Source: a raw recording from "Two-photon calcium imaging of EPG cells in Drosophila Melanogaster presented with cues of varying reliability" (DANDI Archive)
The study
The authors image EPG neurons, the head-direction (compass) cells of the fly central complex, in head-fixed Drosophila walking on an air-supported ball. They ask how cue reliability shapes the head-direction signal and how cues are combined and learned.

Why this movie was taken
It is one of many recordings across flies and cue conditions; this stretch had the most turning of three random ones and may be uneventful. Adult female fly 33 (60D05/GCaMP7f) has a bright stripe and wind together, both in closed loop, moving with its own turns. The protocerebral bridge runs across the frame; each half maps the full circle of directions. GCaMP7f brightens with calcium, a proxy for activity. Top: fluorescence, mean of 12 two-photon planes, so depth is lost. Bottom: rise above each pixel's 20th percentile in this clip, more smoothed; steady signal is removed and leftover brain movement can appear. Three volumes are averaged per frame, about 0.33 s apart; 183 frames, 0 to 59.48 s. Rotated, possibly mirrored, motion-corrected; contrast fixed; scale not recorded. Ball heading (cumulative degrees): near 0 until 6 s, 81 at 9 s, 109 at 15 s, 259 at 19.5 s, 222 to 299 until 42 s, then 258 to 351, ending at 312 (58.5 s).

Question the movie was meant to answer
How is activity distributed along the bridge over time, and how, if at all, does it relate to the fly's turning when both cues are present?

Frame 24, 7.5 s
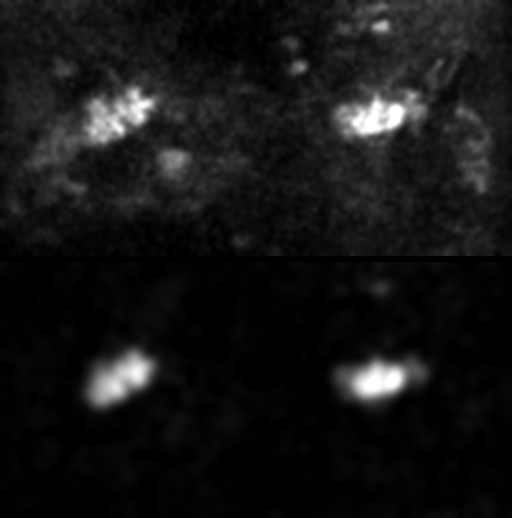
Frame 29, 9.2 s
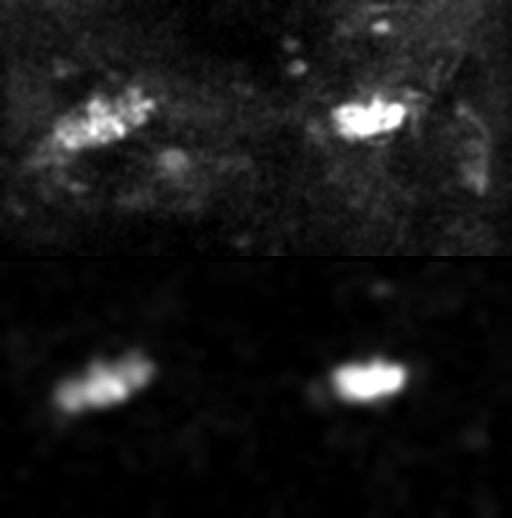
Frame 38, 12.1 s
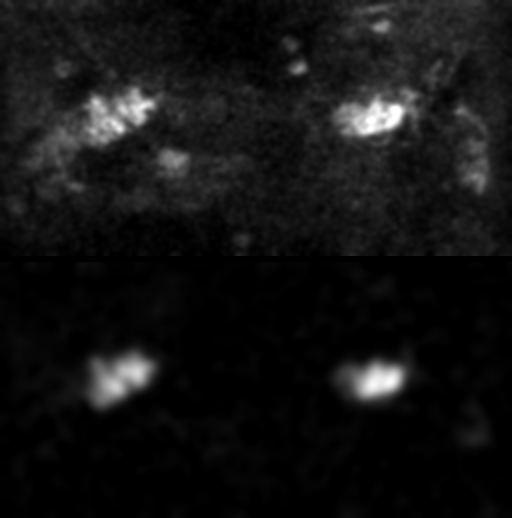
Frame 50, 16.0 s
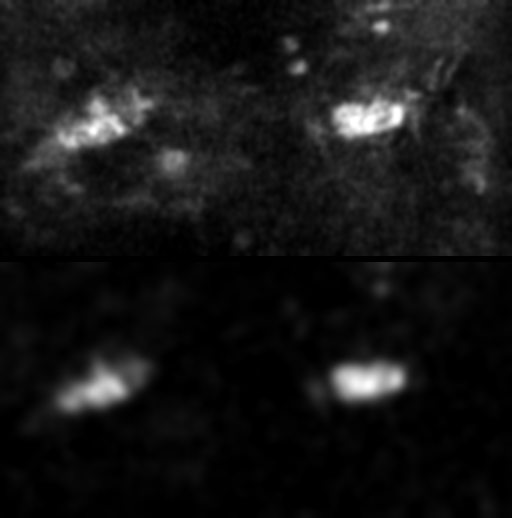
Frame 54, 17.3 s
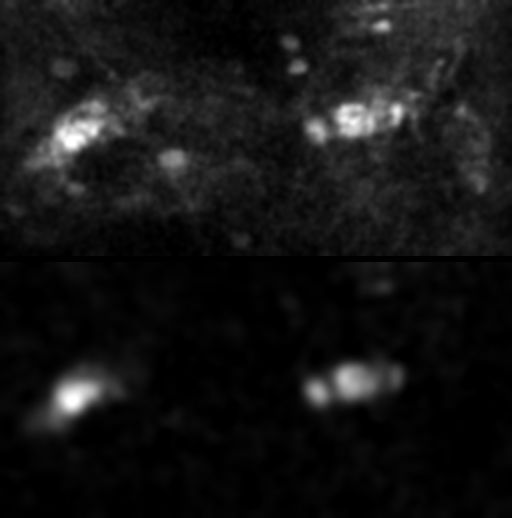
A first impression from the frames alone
Compass slips by up to about 145° and then recovers its original alignment, although both cues are in closed loop. The bump lags heading by about 70° after the first turn and about 145° after the second, stays displaced until about 43 s, then returns to its starting cells as the fly nears 360° and stays within about 35° of the starting alignment. With stripe and wind both moving with the fly, such a large, long slip is unexpected; another fly under the same paired cues held alignment much better. The recovery at the same world heading suggests a retained landmark mapping (inference). The bump estimates assume each half spans 360° and are coarse.

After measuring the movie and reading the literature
Fly compass drifts, then splits while realigning
In one fly with a visible stripe and a wind meant to turn with it, the brain's compass signal fell roughly 110 to 140 degrees out of line with the fly's heading for about 25 seconds, then returned to near its starting alignment while two separate activity patches were lit at once for about 2 seconds.

The test that would settle this, comparing the compass with the recorded stripe and wind positions, could not be run. What follows is one event in one fly.

EPG neurons carry the fly's sense of direction as a patch of activity, seen once in each half of the protocerebral bridge. With stripe and wind turning with the fly, the patch should keep a constant angle to heading. In fly 33 it did not. The offset was 0° at first, 67° after the first turn, 139° after the second, averaged 112° at 27-42 s, and -8° from 48 s. Either half, normalised or not, agrees before 43 s; a clock shift of up to 5 s does not remove it; residual movement is negligible.

'Slip' is only part of it. Gain was 0.16, then 0.59 in the early turns and 1.86 at 20-42 s. In that middle period the same heading gave similar bump positions, so the mapping was distorted, not random. The alignment still changed: headings of 285-300° gave -169° before and +57° after the transition.

The return is the striking part. In six consecutive frames (44.1-45.8 s) two separated patches were lit in both halves, the home patch growing while the far one also grew, which decaying calcium does not explain. The same detector found none in either of the two other paired-cue flies, at any threshold, though it detects most artificial mixtures there. Both flies also tracked better. In wind-only fly 33 and stripe-only fly 37 the detector was too weak to judge. Three volumes are averaged per frame, so alternation faster than 0.33 s is not excluded, and the clip was chosen for turning.

A remembered landmark mapping is only weakly supported. The home patch first appeared about 60-85° from where the starting alignment predicts. With wind alone, this fly's bump favoured the same glomeruli and moved back to them while heading advanced. Offset constancy over the clip is no better than for shifted heading. A preference for certain glomeruli, plus a heading near one full turn, could give the same match. A cue or tracking fault remains possible; wind lag is unlikely.

The source paper reports that individuals differ in tracking accuracy and describes no cue shift in this block; I did not find this slip or two patches in the passages read. Drift in darkness and jumps where a new bump emerges before the old one vanishes are known. I class this as a new case of a known kind.

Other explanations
1. Landmark correction from a retained mapping (first reader), about 20%. For: final alignment within about 20° of the start; a new patch appears instead of a slide. Against: cues were nominally present throughout the error; the home patch at 44.1-44.8 s sat about 60-85° from the position the starting alignment predicts, about 30° at 45.4-45.8 s, and again 40-60° at 46.4-47.1 s, while the far patch stayed within about 25° of the displaced prediction; the same glomeruli are favoured with wind alone. A match near one full turn could be coincidence.
2. The cues did not follow the ball heading (tracking or closed-loop fault), about 10%. Untestable here. Wind-motor lag is unlikely: about 0.4 s for 120°.
3. Only a fixed non-linear heading map, about 5%: fits 18-42 s, fails at 285-300° before and after.
4. Ball reversals between 1.5 s samples, about 5%: could affect the return, not the 25 s offset.
5. Projection, averaging, expression, segmentation or motion artefact, under 5%. Averaging 3 volumes (0.33 s) cannot create a six-frame event from one switch, but a bump alternating faster than 0.33 s would look the same. A blend of before and after is unlikely: far-bin mean was 1.09 against 0.53 before and 0.40 after. The mean of 12 planes can mix depths but cannot explain the same pattern in both halves. The clip was chosen for turning, so it may over-represent slips.

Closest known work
Nearest opened: PMC9286743 (keyword passages), a ring-attractor model in which, for shifts above about 90°, a bump first emerges at the new site and then vanishes at the old one, said to resemble Seelig & Jayaraman 2015 and Kim et al. 2017 (neither opened). Same: two-patch hand-over. Differs: imposed stimulus, model; here no shift is described in the protocol. What is left as new: one unprompted example with about 2 s of overlap.
PMC12321575 (opened in parts): same dataset; individual differences in accuracy; no slip-and-return found in what I read.
PMC5440168 (keyword passages): E-PG drift and 'larger, low frequency shifts' in darkness; here cues were on.
PMC10060160 (keyword passages): mouse drift and resets after imposed cue shifts.
PMC12724720 (keyword passages): fly offset recall after darkness; poor tracking with a cue when octopamine is disrupted.

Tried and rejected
Rejected as causes: clock misalignment, use of one half or no normalisation, residual motion and repeated frames, a fixed heading map for the whole clip (although it holds at 18-42 s), a blend of before and after states.
Went against my reading: the circular-shift null; the home patch missing the starting-alignment prediction at first; scattered single-half two-patch flags outside the event; two-patch detection weak in the wind-only and stripe-only movies.
Unwrapped direction of the bump through 43-46 s depends on normalisation, so I claim no sense of rotation.
Not possible: comparison with cue positions, full-rate heading, the rest of the trial.

